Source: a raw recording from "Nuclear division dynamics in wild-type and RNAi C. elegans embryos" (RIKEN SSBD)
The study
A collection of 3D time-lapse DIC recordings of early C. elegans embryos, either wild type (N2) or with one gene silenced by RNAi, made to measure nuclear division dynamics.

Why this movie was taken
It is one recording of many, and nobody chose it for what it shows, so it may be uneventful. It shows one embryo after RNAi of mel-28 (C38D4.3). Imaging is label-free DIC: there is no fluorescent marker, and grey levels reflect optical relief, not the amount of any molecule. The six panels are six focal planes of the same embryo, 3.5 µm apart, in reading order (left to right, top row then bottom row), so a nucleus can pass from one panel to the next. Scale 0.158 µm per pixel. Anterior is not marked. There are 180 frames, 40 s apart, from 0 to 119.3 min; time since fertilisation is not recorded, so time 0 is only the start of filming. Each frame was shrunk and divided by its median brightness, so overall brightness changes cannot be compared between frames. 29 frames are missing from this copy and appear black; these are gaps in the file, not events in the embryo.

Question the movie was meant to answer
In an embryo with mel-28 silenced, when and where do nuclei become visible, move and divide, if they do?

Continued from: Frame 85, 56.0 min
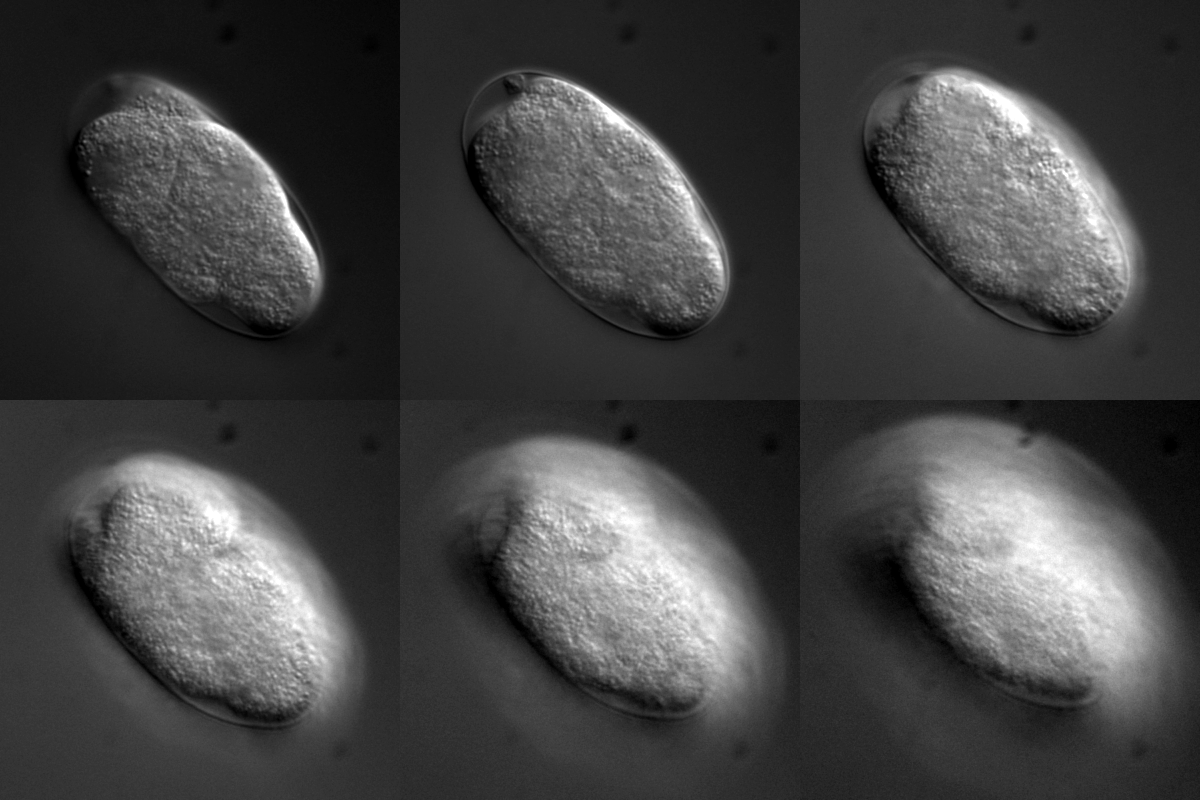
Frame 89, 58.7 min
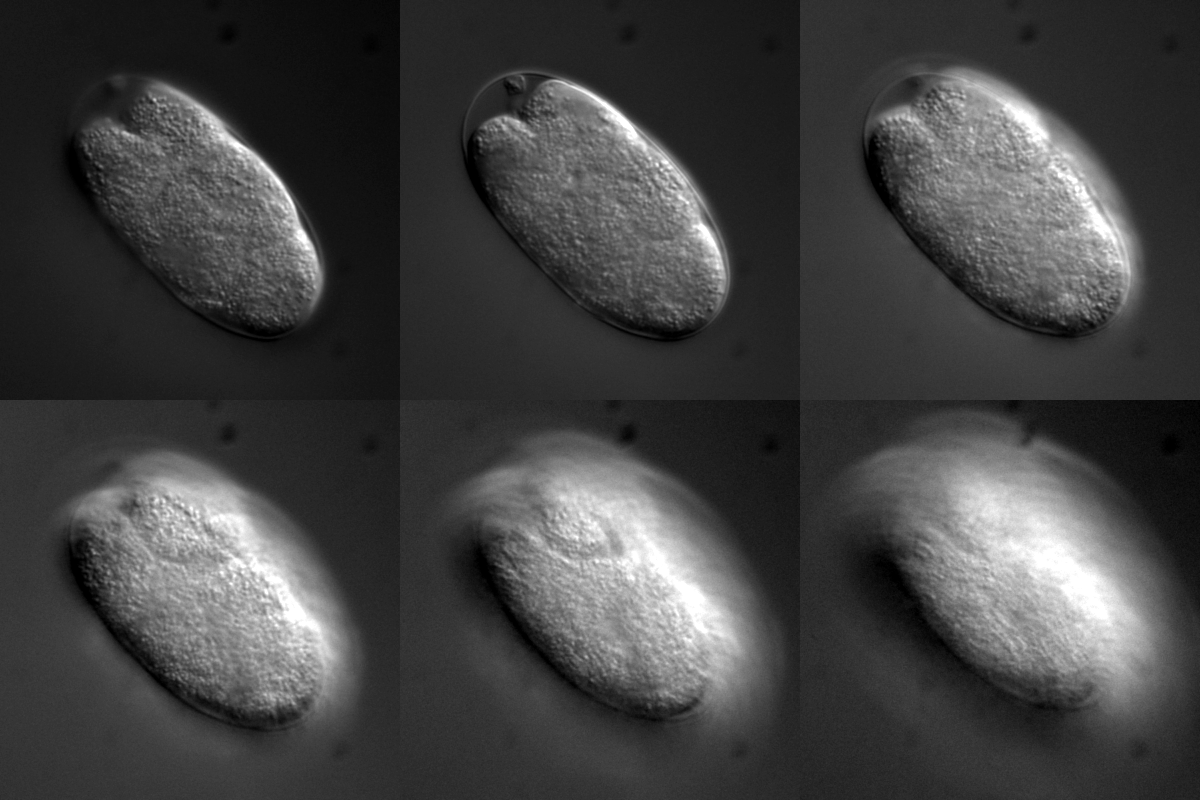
ABa is probably now cleaving, which strengthens the earlier suggestion that the anterior reshaping was mitotic. A shallow step at the anterior end becomes a cleft by 57.3 min, and by 58.7 min it separates two rounded lobes in the upper three planes. The dorsal lobe, beside the probable polar body, extends downward, with a curved border beneath it two planes deeper. These lobes are probably ABa's daughters, their spindle skewed enough to expose the furrow. Continuity across all planes is unresolved, so complete separation is not shown.

ABp may be dividing too. A vague smooth patch near its upper, dorsal side is clearest at 56.7 min and fades by 58.7 min; its diffuse edge and short life fit a spindle pole or aster seen end-on better than a rebuilt nucleus, but no ABp furrow is visible.

EMS and P2 meanwhile spread together: the ventral cleft between them is nearly flat by 58.7 min, probably through adhesion and cortical relaxation. No cell shows a crisp nucleus, though the new anterior lobes are only just forming.

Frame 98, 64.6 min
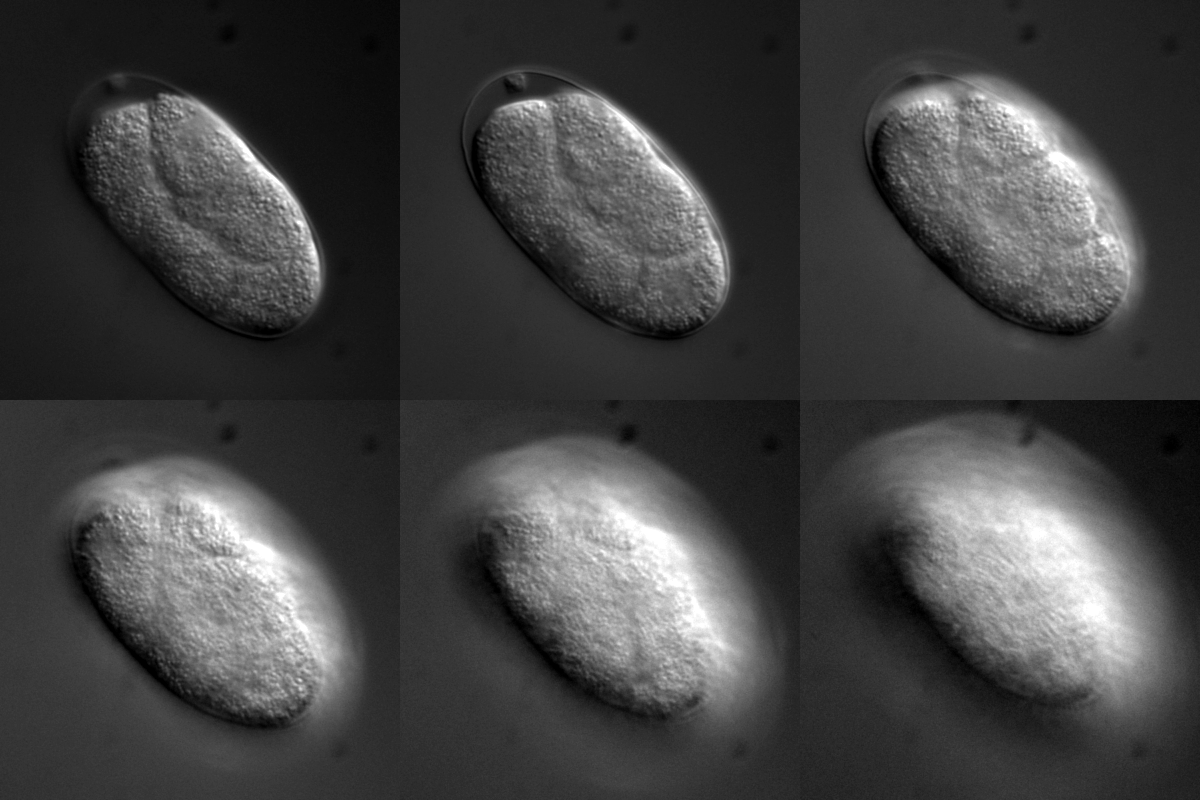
The dorsal AB-derived territory rounds and pinches as if attempting cytokinesis, but the constriction does not persist. By 60.0 min its borders with EMS and P2 sharpen, probably as cortical tension rounds it away from its neighbours. At 61.3 min a dorsal notch narrows it to a waist above the point where it meets EMS and the anterior ventral cell. The notch then opens out, and by 64.0-64.6 min the upper planes show one long mass from the anterior cleft almost to P2. This could be furrow regression, perhaps because trapped chromatin or a poor midzone blocked abscission.

Overlap in depth explains part of it, however. Beneath the dorsal-anterior lobe a curved border is still visible in the deeper planes at 63.3-64.6 min, so that lobe is probably still a separate cell there, either an ABa daughter or part of a dividing ABp.

The border between the anterior ventral cell and EMS, sharp at 61.3 min, is also lost from the upper planes by 62.6 min, through tilting or regression. The EMS-P2 border shows clearly at 61.3-62.6 min and remains visible below the top plane, supporting their separation. A soft clearing beneath the dorsal cortex at 64.0-64.6 min lacks a nuclear outline.

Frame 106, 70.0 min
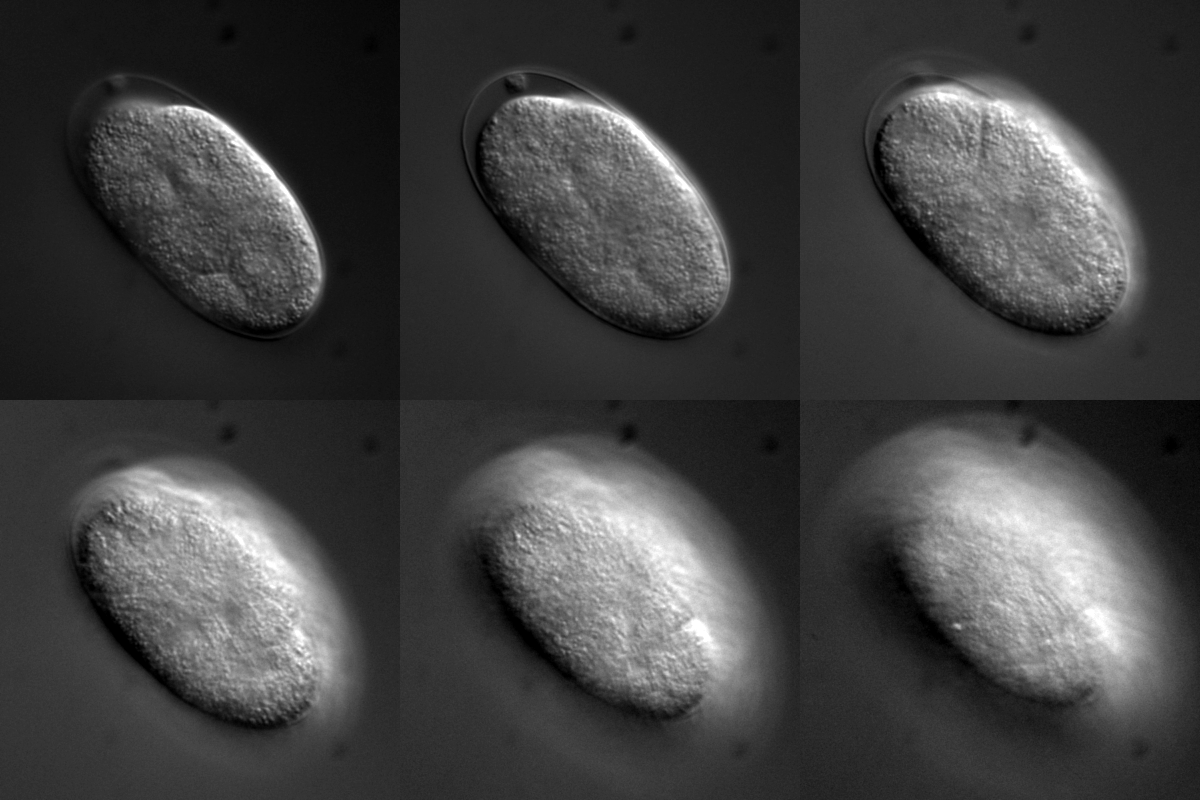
The cells are pressing tightly together, probably through the post-mitotic adhesion and cortical relaxation seen earlier, while a new shape change begins at the posterior. The anterior cleft shallows progressively, and the long curved border between the dorsal AB-derived territory and EMS breaks up and mostly fades by 69.3-70.0 min. The top two planes now look almost like one smooth mass. This could be furrow regression after failed abscission, but the cleft survives as closely spaced lines in the third plane, so at least part of that boundary persists and tilted contacts explain much of the apparent continuity.

Near the ventral-posterior side, a small rounded outline emerges in the top plane at 69.3-70.0 min beside a softer clearing. EMS or P2 may be starting mitosis about 22 min after P1's furrow, though shifting contacts could expose the same outline. A sharp dorsal-posterior notch in the deepest planes also hints at local contraction. I see neither a complete new division nor a crisp nucleus.

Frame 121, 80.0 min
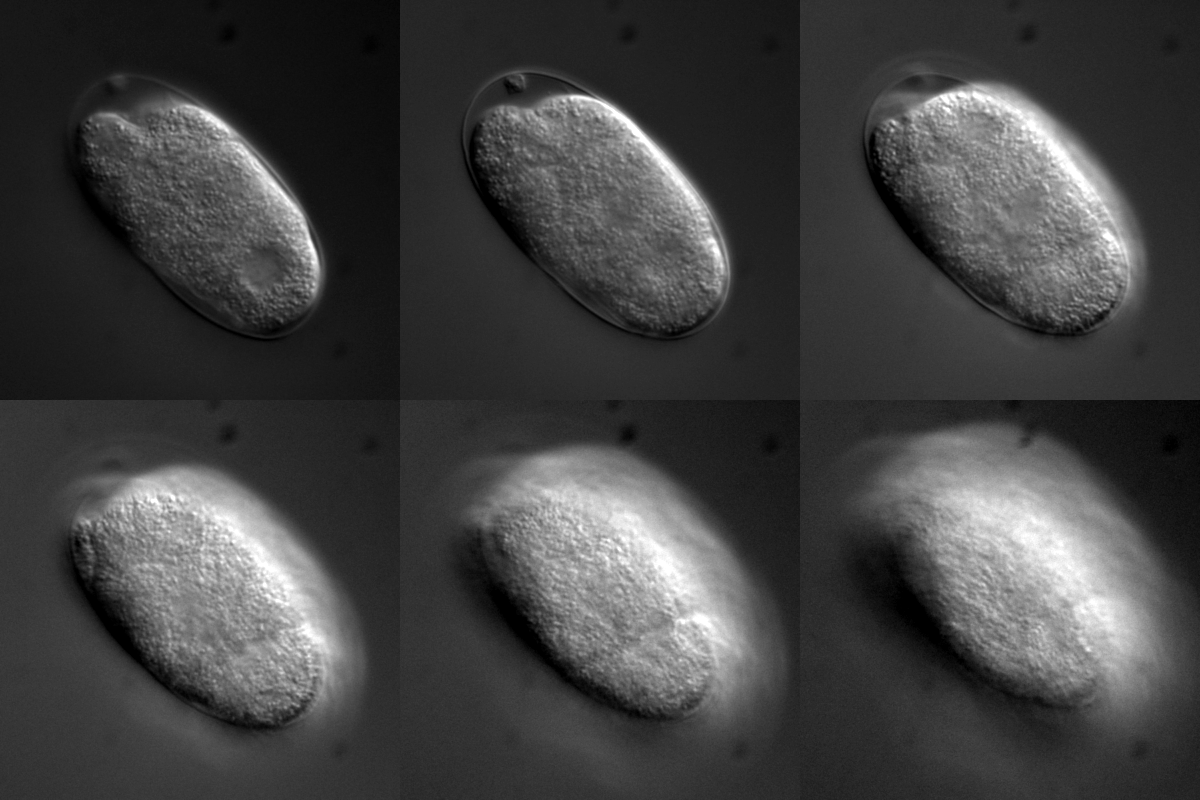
The anterior AB-derived cells are probably attempting another cleavage, while one posterior cell builds the best candidate nucleus so far. From 72.0 min a curved border sharpens around the ventral cell, probably EMS, and by 74.6 min it bulges toward the anterior. Such rounding suggests mitotic cortical tension, but the border fades from the top plane by 78.6-80.0 min and I see no EMS furrow.

At 76.6 min a notch opens at the anterior tip, setting off a small lobe that persists through 80.0 min. Following contractions near 40 and 57 min, it suggests that the AB cell cycle still runs at roughly 17-20 min intervals. Complete division is unproven.

Near the posterior end, probably in P2, a smooth clearing is measurable from about 71 min, roughly 3 µm wide, and widens to about 5 µm by 76.6 min, staying through 80.0 min. Its steady growth and persistence favour a nucleus swelling slowly during a long interphase, perhaps with residual MEL-28, although an aster remains possible. The rounded outline there at 70.0 min did not become a visible division.

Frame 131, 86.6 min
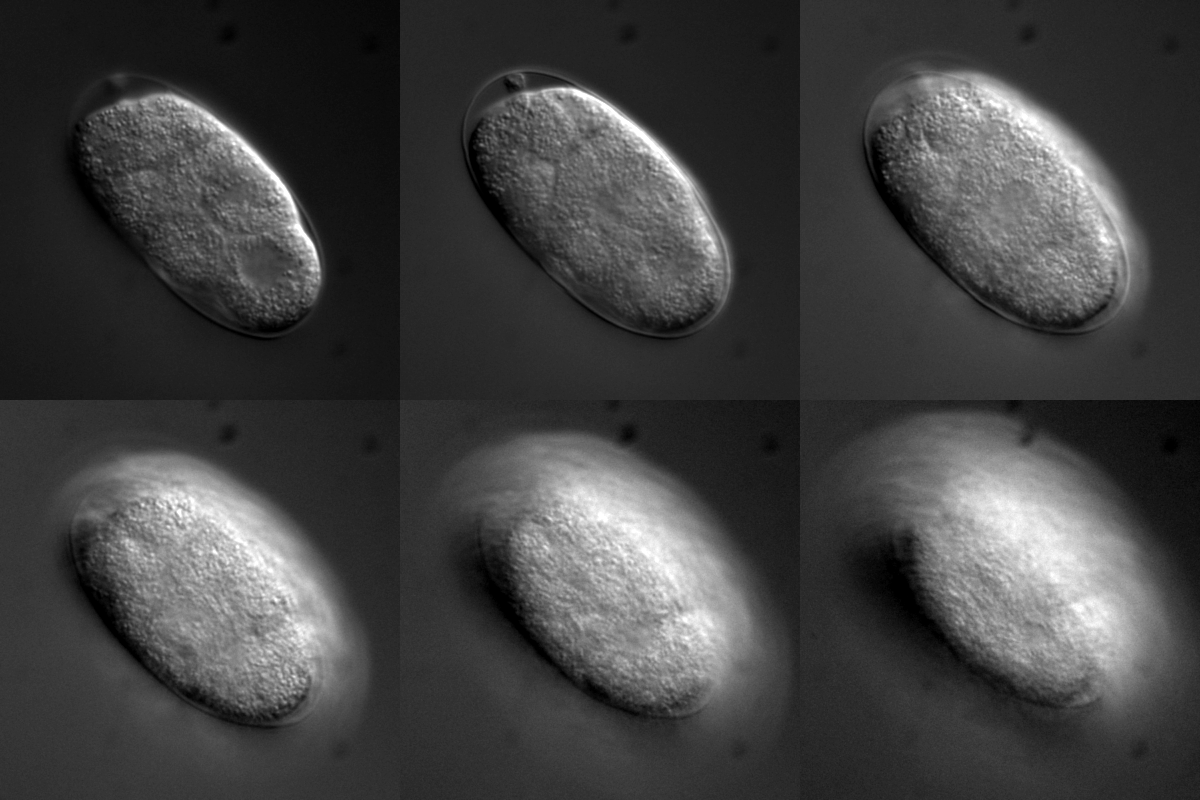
P2, probably the cell holding the posterior clearing, is still swelling it: the clearing widens from about 5-6 to 7 µm and gains a crisper edge between 80.0 and 86.6 min. Growth and persistence for over 10 min now make a nucleus much likelier than an aster. Its envelope probably imports protein slowly through few pores, helped by a long interphase, now nearly 40 min after P1's furrow. Residual MEL-28 could contribute.

P2 also rounds against its neighbours, with a dorsal notch at 82.0 min, a ventral notch at 83.3 min and a distinct curved border by 86.6 min. Rising cortical tension before mitosis could do this, but the nucleus remains and P2 has not divided.

The anterior AB-derived cells flatten and their surface notch closes, yet branching borders appear inside, clearest one plane down. This supports at least some separate cells there, with compaction rather than complete furrow regression. Softer clearings in the mid-embryo and dorsal region may be smaller nuclei or asters.

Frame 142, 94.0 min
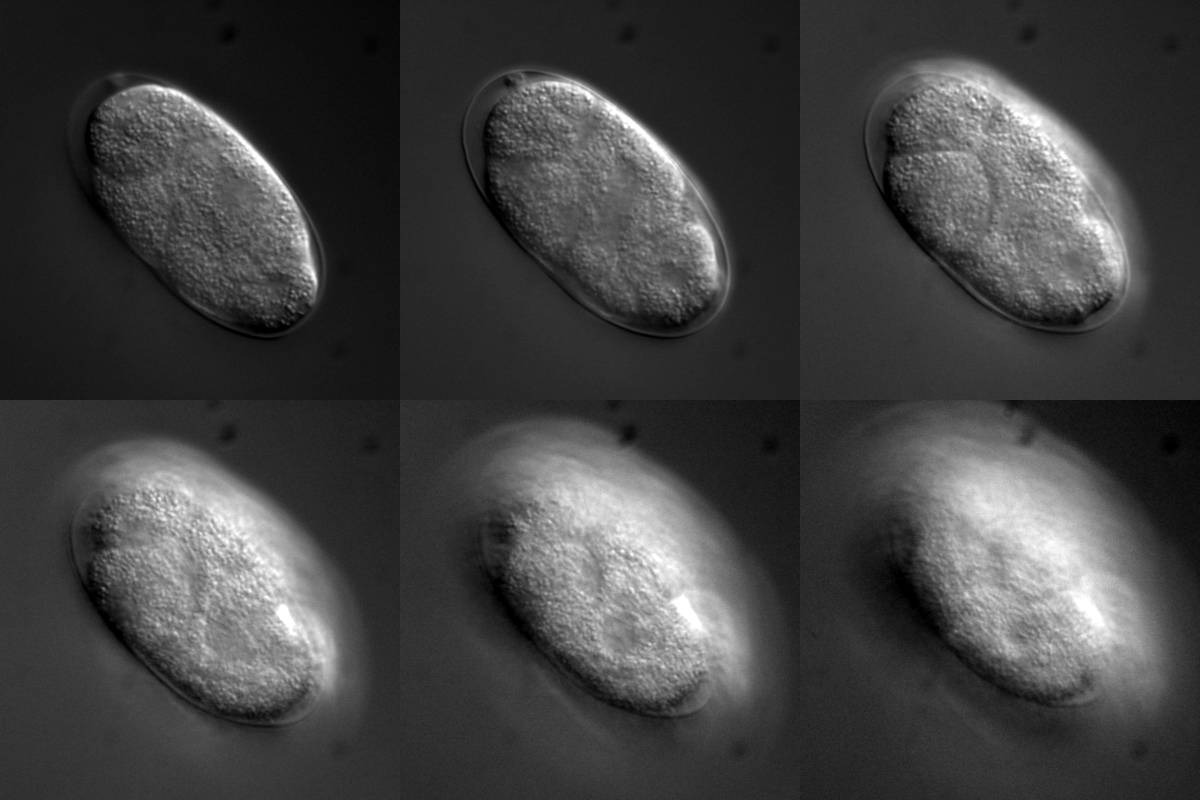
The anterior AB-derived cells are rounding again, probably as mitotic cortical tension rises. They draw back from the anterior shell by 90.6-94.0 min, and borders sharpen in the middle planes. By 94.0 min the third plane shows one border separating an anterior cell from a rounded ventral cell, and another curving behind the ventral cell. These borders make complete furrow regression there less likely. The timing, after shape changes near 40, 57 and 76 min, fits an AB cycle still running about every 18 min, although no new furrow is proven.

P2 is probably breaking down its nuclear envelope for mitosis, about 45 min after P1's furrow. Its nucleus is crisp to about 91 min. At 91.3-92.0 min the clearing reaches through the upper three planes with a softer edge while P2 rounds off behind a deepening dorsal notch, from which a border runs inward. By 94.0 min only small, diffuse patches about 3 µm across remain, and no plane holds a nucleus like the earlier one. A shift in depth should have left a crisp nucleus somewhere, so breakdown is the better explanation, and the patches may be asters or a nuclear remnant. No P2 furrow is visible yet.

Another broad, smooth clearing in the deeper posterior half may be a neighbouring cell's nucleus or an aster.

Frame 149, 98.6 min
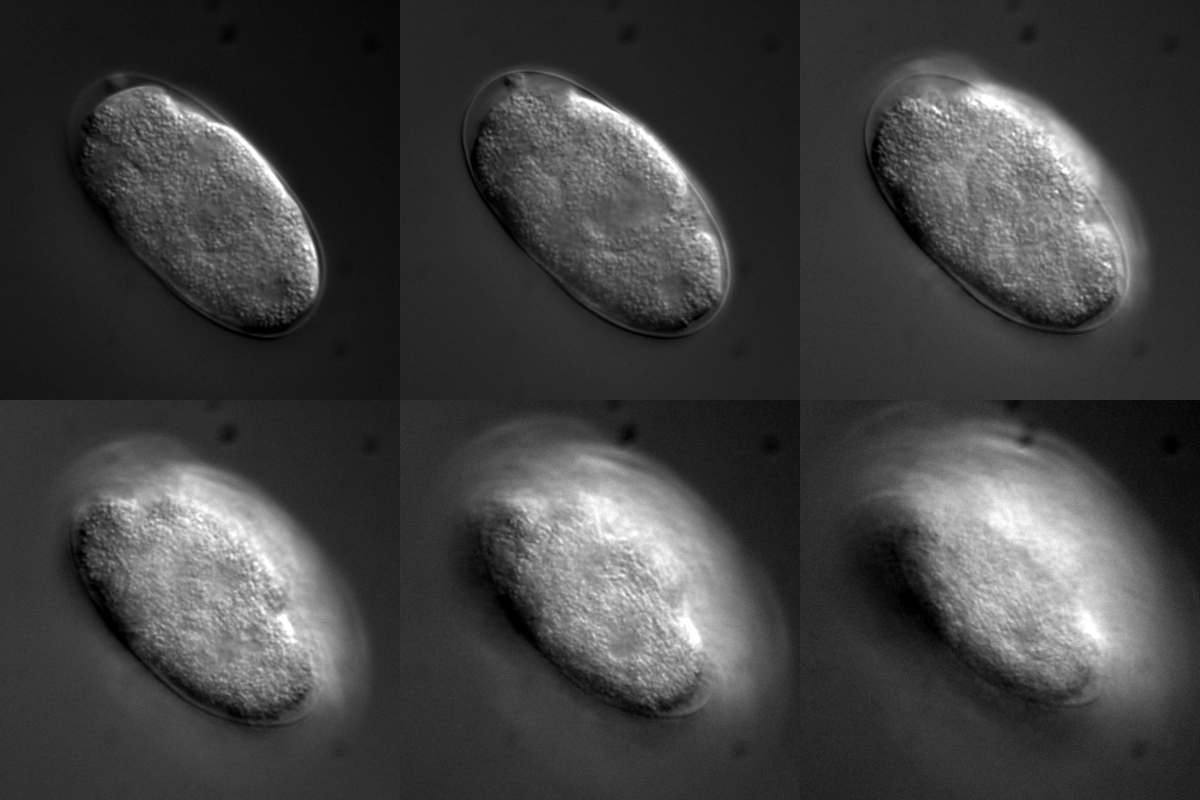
P2 is probably passing through mitosis. At 95.3-97.3 min no plane holds the crisp nucleus seen up to 91 min; only diffuse patches 2-3 µm wide remain, as expected of asters or a remnant. P2's posterior tip dents from 94.6 min and the dent is still faintly visible at 98.6 min. It may be a furrow beginning in P2: in another embryo with the same RNAi, P2's nucleus dissolved, a dent cut into the posterior tip, and two nuclei then formed. Here I cannot follow a boundary inward from the dent, so a passing contraction or failed cleavage remains possible. By 98.6 min a small, soft clearing appears at the tip in the upper two planes, perhaps the first sign of nuclear rebuilding.

The anterior AB-derived cells are probably finishing another mitotic episode: they round, then relax and spread. The border between the anterior and ventral cells stays sharp in the third plane until about 95 min, then fades as both cells press back toward the anterior shell. A curved edge of the ventral cell persists one plane higher at 97.3 min, so tilting or compaction explains the fading at least partly; furrow regression remains possible. A new dorsal-anterior notch opens by 97.3 min and deepens across several planes by 98.6 min, perhaps an ingressing furrow.

The dorsal mid-embryo cell develops a broader, elongated granule-poor zone, about 10 µm long and without a crisp envelope, which fits a spindle or asters better than a nucleus.

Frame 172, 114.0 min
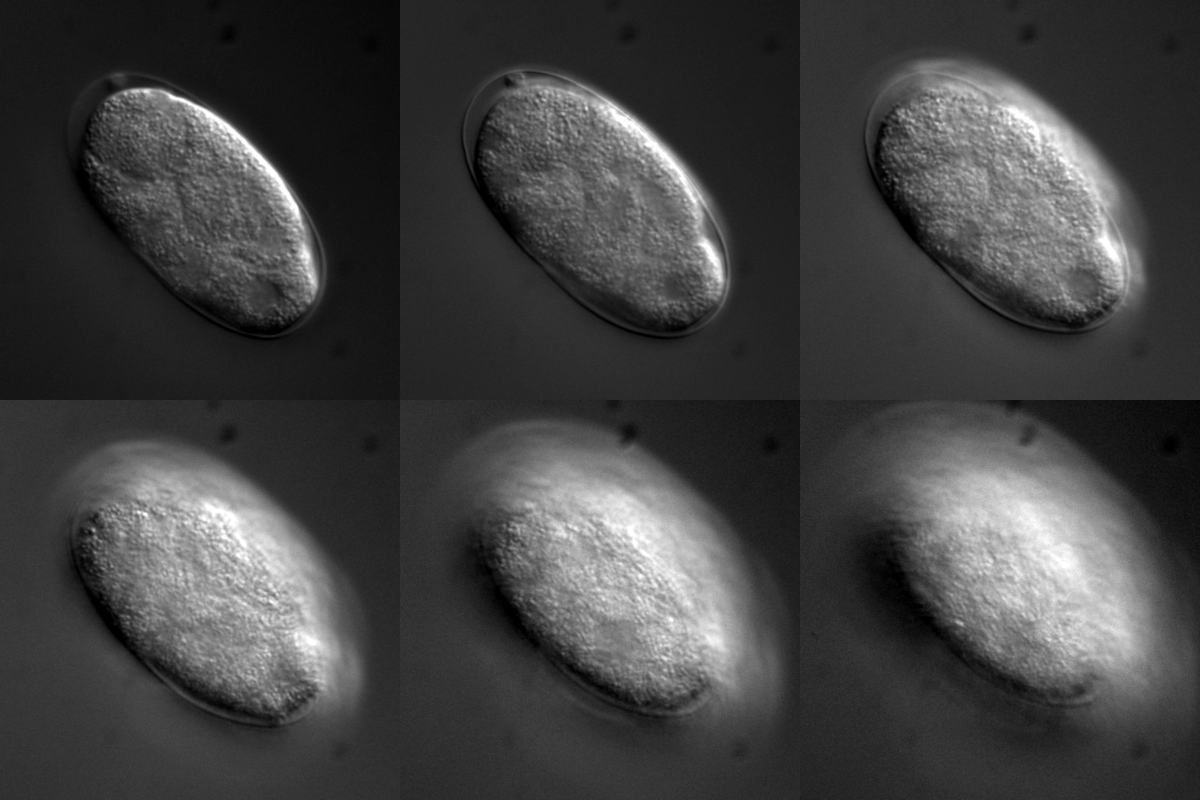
The cell at the posterior tip, P2 or a daughter of it, is rebuilding a nucleus. From about 99.3 min a clearing about 4 µm across, clearly smaller than the nucleus lost near 92-94 min, sits close to the tip in the top two planes; by 114.0 min it spans the upper three planes and is about 5 µm across. Breakdown followed by slow regrowth fits one completed mitotic cycle, with an envelope that again imports slowly. The smaller size could mean that a daughter received less chromatin or cytoplasm, or that swelling is incomplete. No cleavage between P2 daughters is proven. The dorsal notch beside the cell sharpens again by 114.0 min, but no furrow crosses it.

A dorsal AB-derived cell rounds up meanwhile: one continuous curved border encloses it in the upper planes at 99.3-101.3 min, around a granule-poor zone, probably as mitotic tension rises. At 104.0 min two dorsal notches flank a lobe, and a wedge-shaped territory is outlined below it. The middle notch is gone by about 107 min and the anterior one by 111.3 min. That looks like attempted cytokinesis followed by relaxation or regression, though cleavage hidden in depth remains possible.

Deeper, a second round clearing is distinct at about 99-110 min, with a curved border beside it at 108-111 min, so a ventral-posterior cell probably also holds a nucleus. By 114.0 min a border again outlines an anterior cell containing a broad, soft-edged clearing, either a poorly formed nucleus or an aster.

